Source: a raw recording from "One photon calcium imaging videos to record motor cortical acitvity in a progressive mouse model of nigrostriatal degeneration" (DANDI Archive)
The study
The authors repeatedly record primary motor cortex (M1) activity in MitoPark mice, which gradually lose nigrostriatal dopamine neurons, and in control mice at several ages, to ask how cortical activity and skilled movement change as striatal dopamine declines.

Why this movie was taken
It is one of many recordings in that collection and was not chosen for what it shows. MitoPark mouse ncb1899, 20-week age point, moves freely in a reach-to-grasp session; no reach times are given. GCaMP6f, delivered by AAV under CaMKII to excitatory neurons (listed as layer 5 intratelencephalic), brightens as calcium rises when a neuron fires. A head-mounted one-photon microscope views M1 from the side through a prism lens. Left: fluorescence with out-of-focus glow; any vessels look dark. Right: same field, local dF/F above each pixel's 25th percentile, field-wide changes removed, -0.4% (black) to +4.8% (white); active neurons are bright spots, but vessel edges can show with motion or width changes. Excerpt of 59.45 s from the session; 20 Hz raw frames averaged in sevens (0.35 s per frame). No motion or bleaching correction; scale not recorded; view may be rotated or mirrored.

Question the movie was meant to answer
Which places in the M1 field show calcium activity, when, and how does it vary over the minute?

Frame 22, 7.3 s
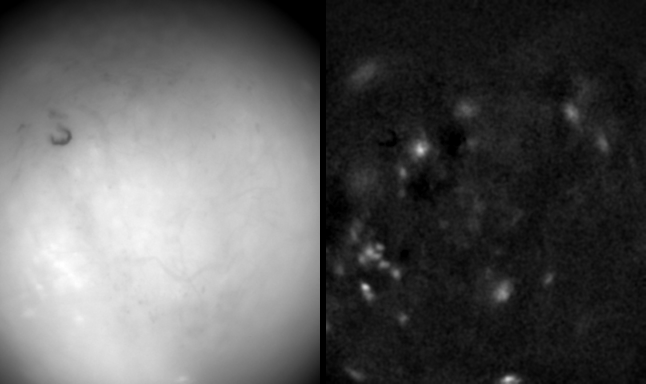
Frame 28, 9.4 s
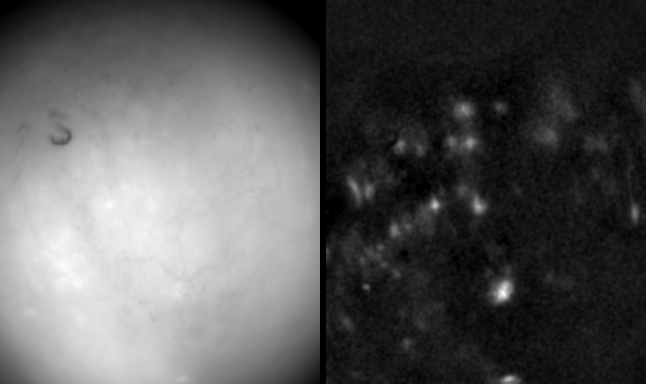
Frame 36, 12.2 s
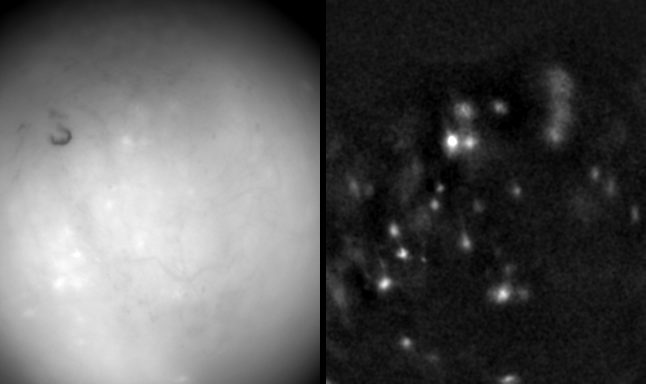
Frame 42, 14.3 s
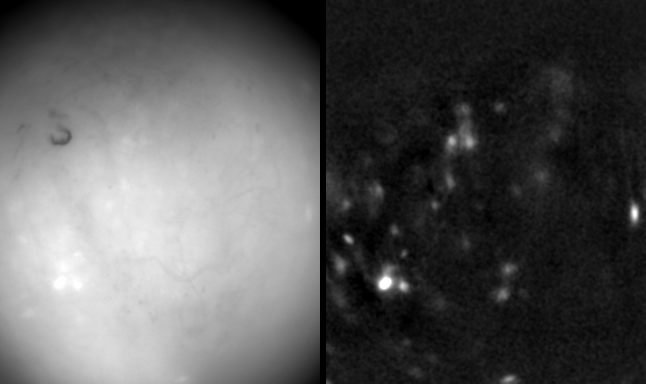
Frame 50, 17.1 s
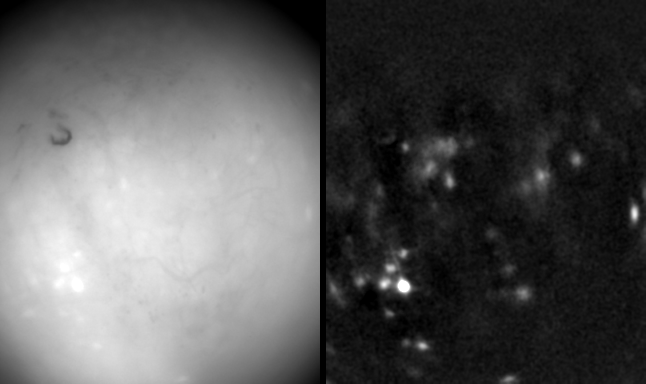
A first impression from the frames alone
Repeated slow top-to-bottom recruitment within one strip of M1. In several separate bouts, sources high in this strip light first and somata below follow seconds later. The upper source at 7.3 s is followed by the mid-field soma at 8.4 s. The upper pair (10-13 s) is followed by the sharp soma below it (14.3-16 s). The broad upper source (from 30.1 s) is followed by mid-column haze (31.8 s) and the base soma (33.6-33.9 s). The branched upper group (50.4 s) is followed by its base soma (51.8-53.9 s), a second soma beneath (54.2 s) and another below that (57.4 s). The notes describe each step but not this repeated order. Bright apical-like processes point toward the top, so the order may run superficial to deep. Lags of 1-4 s are far too slow for axonal or dendritic conduction, so slow network recruitment, or upper-dendrite drive preceding somatic firing, is a guess. Selection is a real risk: in the 38.8-42 s bout a mid-strip soma is on by 39.5 s, before the upper source joins at about 41.3 s.

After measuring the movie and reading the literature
Repeated top-down cell order is not shown
In this one-minute recording of a mouse's motor cortex, cells in a vertical strip do light up seconds apart, but only one of the four bouts runs clearly from top to bottom, and cell pairs that recur are about as often bottom-first as top-first.

The tests that would settle this, the full session with reach times and a confirmed depth axis, could not be run. On the minute available, repeated top-to-bottom recruitment is not shown: 1 of 4 bouts runs downward with some support.

The individual steps are real. The upper source rises at 6.6 s, a mid-field cell at 8.0 s and a lower one at 14.4 s, and the last bout runs from about 50 to 57.4 s. Tissue shift is at most 0.2 px.

Counting all detected cells in the strip removes the pattern as a repeated rule. Bout 4 is positive in all 12 analysis variants and reaches p 0.05 or below in all six narrow-strip ones, uncorrected. Bout 3 is negative in 11 of 12. Bouts 1 and 2 change sign with the settings. Of 67 cell pairs active together in at least two bouts, 16 were always top first and 14 always bottom first. A threshold-free comparison of rise rates shows no direction (p 0.30-0.45).

Several measurements lean the other way. Downward pairs make up 55-57% in the first event set, with p 0.026-0.088 against shifted traces at 4.2 s and 0.059-0.083 against shuffled positions. Removing only a global mean from the raw fluorescence gives p 0.017 and 0.028 in the narrow strip. Hand-named sources give positive correlations in three of four bouts, none significant, and one onset rule puts an upper source first in bout 2. With ring background on the raw panel the lean is absent (p 0.19-0.67). Strips elsewhere in the six movies reach similar values in both directions, and two controls lean downward.

Power limits the conclusion: the test finds eight ordered events per bout in 93% of simulations but three in only 12%. A sparse order remains possible.

Averaging to 0.35 s cannot make lags of seconds, but a short excerpt with four bouts and many cells readily offers a chance order. That selection is my best explanation (about 80%). What drives the staggering is untested. A dendrite-first account is also untested here; published layer 5 data from visual cortex show tight dendrite-soma coupling, and laminar spike delays in sensory cortex are milliseconds and mostly upward.

The nearest paper opened reports sequential, action-related firing of motor cortex pyramidal cells (PMC13149988). The passages read of the apparent source paper report synchrony and reach encoding, not depth order. Nothing established here is new.

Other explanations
1. Weak or sparse downward order in this strip (about 15%). For: bout 4, and the lean in some pair tests. Against: bout 3 negative in 11 of 12 variants, bouts 1-2 of no stable sign, recurring pairs not top-first, flat threshold-free result. Power: the test finds 8 ordered events per bout in 93% of simulations, 5 in 45%, 3 in 12%, so a sparse order is not excluded.
2. Upper dendrites driving somata of the same cells (about 2%). No process was traced between a named pair. Published layer 5 soma and tuft transients in V1 are highly correlated (PMC6974354), which fits lags of seconds poorly. Not directly tested here.
3. Display processing (blur subtraction, percentile zeroing, clipping at black) shaping onsets (about 3%). Left-panel traces match the right (median r 0.97) and the order conclusion is the same with ring background, but removing only a global mean gives more downward lean in the narrow strip, so background haze matters.
4. Motion: shift at most 0.2 px makes it unlikely.

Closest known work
Nearest: PMC13149988 (opened, passages): M1 pyramidal cells in freely moving mice activate sequentially around a lever press. Same: staggered pyramidal calcium events. Different: aligned to action, not tested here, and not ordered by depth in the passages read. Nothing established is left as new; only the one downward bout is unexplained.
PMC13252005 (opened, passages): appears to be the source; synchrony and reach encoding, no depth order in passages read.
PMC5681572 (opened, passages): rat S1 laminar spike delays, predominantly upward, milliseconds; different area, direction and time scale.
PMC6974354 (opened, passages): layer 5 soma-tuft calcium coupling in V1; bears on the dendrite account.

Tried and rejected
Whole field, six directions: z 1.91 (0 degrees) to -2.38 (150 degrees), uncorrected, no downward excess. Strip thirds: none significant; nearest narrow strip 20-40 s, p 0.055. Sliding strips in six movies: z above 1.5 in 9% here, 23% and 27% in two controls, more than the roughly 7% a normal distribution gives; strips overlap. Earlier threshold dependence: wide 0.492 (p 0.60) at the low setting, 0.576 (p 0.105) at the high; narrow 0.526 (p 0.21) and 0.562 (p 0.20). Chains under circular shift: p 0.17 for count, 0.28 for difference. Positive control: dense synthetic order found in 30 of 30 runs.

Projection, averaging, excerpting: averaging seven frames (0.35 s) cannot create lags of seconds but blurs near-ties. A prism view with out-of-focus glow can merge cells. A one-minute excerpt with four bouts is what makes a chance order easy to find.

